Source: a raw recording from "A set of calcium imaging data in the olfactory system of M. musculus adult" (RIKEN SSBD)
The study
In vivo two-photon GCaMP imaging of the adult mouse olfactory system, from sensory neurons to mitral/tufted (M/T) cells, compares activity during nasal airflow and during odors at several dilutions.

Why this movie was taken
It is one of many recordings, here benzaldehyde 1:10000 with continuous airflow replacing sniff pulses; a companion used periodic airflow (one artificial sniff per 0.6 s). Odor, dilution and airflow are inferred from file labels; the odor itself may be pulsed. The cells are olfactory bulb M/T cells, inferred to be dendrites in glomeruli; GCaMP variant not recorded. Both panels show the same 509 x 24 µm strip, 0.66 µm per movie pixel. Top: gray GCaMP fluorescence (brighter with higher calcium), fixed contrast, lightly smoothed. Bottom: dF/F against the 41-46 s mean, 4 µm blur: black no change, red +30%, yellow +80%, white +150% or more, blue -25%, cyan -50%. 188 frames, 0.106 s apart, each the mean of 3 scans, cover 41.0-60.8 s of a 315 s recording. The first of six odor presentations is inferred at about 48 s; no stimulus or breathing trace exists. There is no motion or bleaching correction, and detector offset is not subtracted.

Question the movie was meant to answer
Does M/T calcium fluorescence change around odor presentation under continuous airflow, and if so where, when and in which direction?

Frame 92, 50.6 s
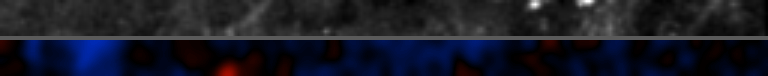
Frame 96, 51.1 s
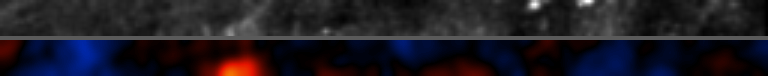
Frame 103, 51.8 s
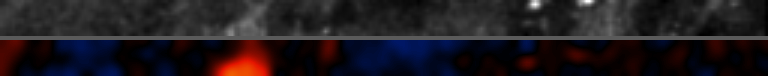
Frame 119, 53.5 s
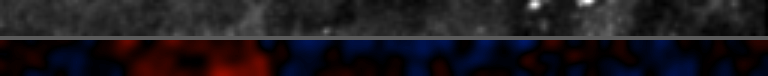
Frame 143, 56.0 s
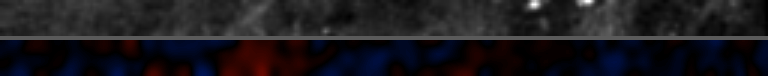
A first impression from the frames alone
Dendrites that joined both shared bursts rise again alone, slowly, and stay raised for seconds. Seen: the patch bursts with its neighbours, falls to about baseline, reappears from about 50.5-50.6 s, averages about +40-45% at 51.3-51.8 s, and tapers until about 58 s while the main burst domains are near or below baseline. Known: a single GCaMP transient here clears in about 0.6 s, so slow indicator decay alone cannot produce this plateau. Inference: one local group of M/T dendrites has a second phase, possibly from prolonged glutamate, a late-firing cell, release from inhibition, or a glomerulus recruited late. The earlier notes report the same late patch in the companion recording, which weakens local drift as the cause.

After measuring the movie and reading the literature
One patch of dendrites brightens a second time
After brief calcium bursts shared with its neighbours, one patch about 33 µm wide of presumed olfactory bulb output-cell dendrites lit up again about two seconds after the first burst and faded over several seconds, in both of two recordings of the same strip.

What could not be tested comes first. Odor timing is not recorded, there is no calcium-insensitive channel, and each movie holds one of six presentations. The cause is therefore open, and the case rests on one patch in two recordings of one strip.

During the first inferred benzaldehyde presentation most of this bulb neuropil brightens twice, 0.63 s apart, then goes dark within half a second. One patch about 33 µm wide, at the strip's lower edge below an oblique process, does more. After the bursts it falls slightly below baseline, brightens again from 50.6 s to about +80%, and fades with a time constant near 1.85 s until about 58 s. Of 48 tiles covering the strip, 32 burst in both movies but only 1 has a late rise above 20% in both. The companion, with one artificial sniff per 0.6 s, shows the same patch (map correlation 0.93), half as bright and 0.42 s later.

Processing is an unlikely source. Averaging three scans (0.1 s) and light smoothing cannot create a rise lasting seconds in one place, and the rise is in the gray fluorescence as well as the normalised panel. Gamma correction and unknown black level affect its size, not its presence. Image shifts are at most half a pixel, and shifting the image 6 pixels vertically changes the patch by 4% at most. The excerpt hides the other presentations and the strip edge cuts the patch, so its full extent is unknown. Slow indicator decay is excluded because the signal had already returned to baseline.

Several measurements limit the first reading. The rise takes 0.6 s, not long. Two tiny spots further right also stay raised under continuous airflow, but not in the companion. Part of the early burst may be haze, although the patch's bright spot exceeds its surroundings in both bursts. The patch precedes its left neighbour by about 0.1 s at the burst in both movies, but not the strongest and right domains in the companion. Its sniff modulation grows late only about as much as its brightness, so this does not show stronger sniff drive.

An OFF or rebound response, prolonged sensory input and a long-lasting intrinsic depolarisation all remain. The nearest paper opened, PMC13066794, reports seconds-long OFF responses in M/T glomerular dendrites, with ON and OFF groups nearly exclusive. What is left as new is one patch that brightens in both phases, if the late phase is an OFF response. PMC4219419, PMC8059884 and PMC6597857 give related late or prolonged responses. The source paper could not be found or read. I rate this a real new case of a known kind.

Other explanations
1. Slow indicator decay: excluded by the return to or below baseline and the second onset. <2%.
2. Drift, movement or focus: shifts of at most 0.5 px, static landmarks flat, same patch shape in the companion. Local z-movement cannot be strictly excluded without a second channel. About 4%.
3. Post-odor (OFF) or rebound excitation. For: starts about 1.1 s after the last shared burst; mitral OFF responses are known. Against: neighbours have equal or deeper troughs without rebound; odor-off time unknown, so the deciding test (vary odor duration) cannot be run. About 38%.
4. Prolonged or delayed sensory or glutamate drive to one glomerulus. For: sniff modulation continues through the late phase. Against: sniff gain relative to brightness hardly changes, and simple washout should leave no trough. Needs input imaging. About 27%.
5. Intrinsic long-lasting depolarisation or tufted-cell amplification. Fits a plateau of seconds; no test possible here. About 20%.
6. Spontaneous event coinciding with odor: same place and similar delay in 2 of 2 recordings argue against, but n is 2. About 8%.
7. The patch's early burst is haze and it has only a late response: weakened by spot-minus-surround excess in both movies and earlier half-rise than the left neighbour, not excluded. About 15% (overlaps with 3-5).

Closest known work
Nearest opened: PMC13066794. Passages around search words were read, not whole papers.
- PMC13066794 (opened): glomerular M/T dendrites in Thy1-GCaMP6f mice show OFF responses lasting seconds. Same: dendritic calcium signal, seconds-long post-odor excitation, suppression of ON-responding glomeruli. Differs: ON and OFF ensembles described as nearly mutually exclusive, whereas this 1 patch brightens in both phases; 5 s or 1 s odors. Left as new: one example of both phases in one patch, under controlled airflow, with odor timing unknown.
- PMC4219419 (opened): mitral cells show slow-rise, slow-decay and occasional off responses; no off responses in almost 1,000 tufted-odor pairs. Differs: single cells, about 7 Hz.
- PMC8059884 (opened): glutamate onto M/T dendrites shows prolonged increases returning slowly after odor offset and slow rises, differing among glomeruli. Differs: glutamate; no burst-trough-second phase in the passages read.
- PMC6597857 (opened): M/T calcium after one artificial sniff can be multiphasic and outlast sensory input, the prolonged part often longer than 4 s, with diversity among sister tufted cells. Close in kind; differs in timing relative to one sniff.
- PMC3578271 (opened): OFF responses in juxtaglomerular neurons, proven by varying odor duration. Different cells.
- PMC5890244 (opened): sister M/T cells of the M72 glomerulus (benzaldehyde is a ligand) respond with diverse timing; first sniff only.
- PMC6397952 (opened): M/T cells responding to concentration decrements.
- PMC6772924 (Carlson 2000): not available; known only by citation in PMC6597857.

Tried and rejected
- 'Sniff coupling is enhanced in the late phase' (my first draft): withdrawn. Relative to current brightness it is 0.187 against 0.15-0.17.
- An apparent phase gap above 100 degrees to the left neighbour came from fitting different periods; with one fixed period it is about 28 degrees, 47 ms.
- 'The patch leads the other domains': true only against the left neighbour in both movies; the strongest and right domains tie with it in the companion.
- A third matrix-factorisation component mixed burst and late signals and was not used.
- 'Strictly alone': weakened by small sustained spots in the continuous movie only.
- 'Stronger without sniff pulses' (+71% against +36%): one presentation each, not claimed.
- Drift and saturation as causes: checked and rejected.

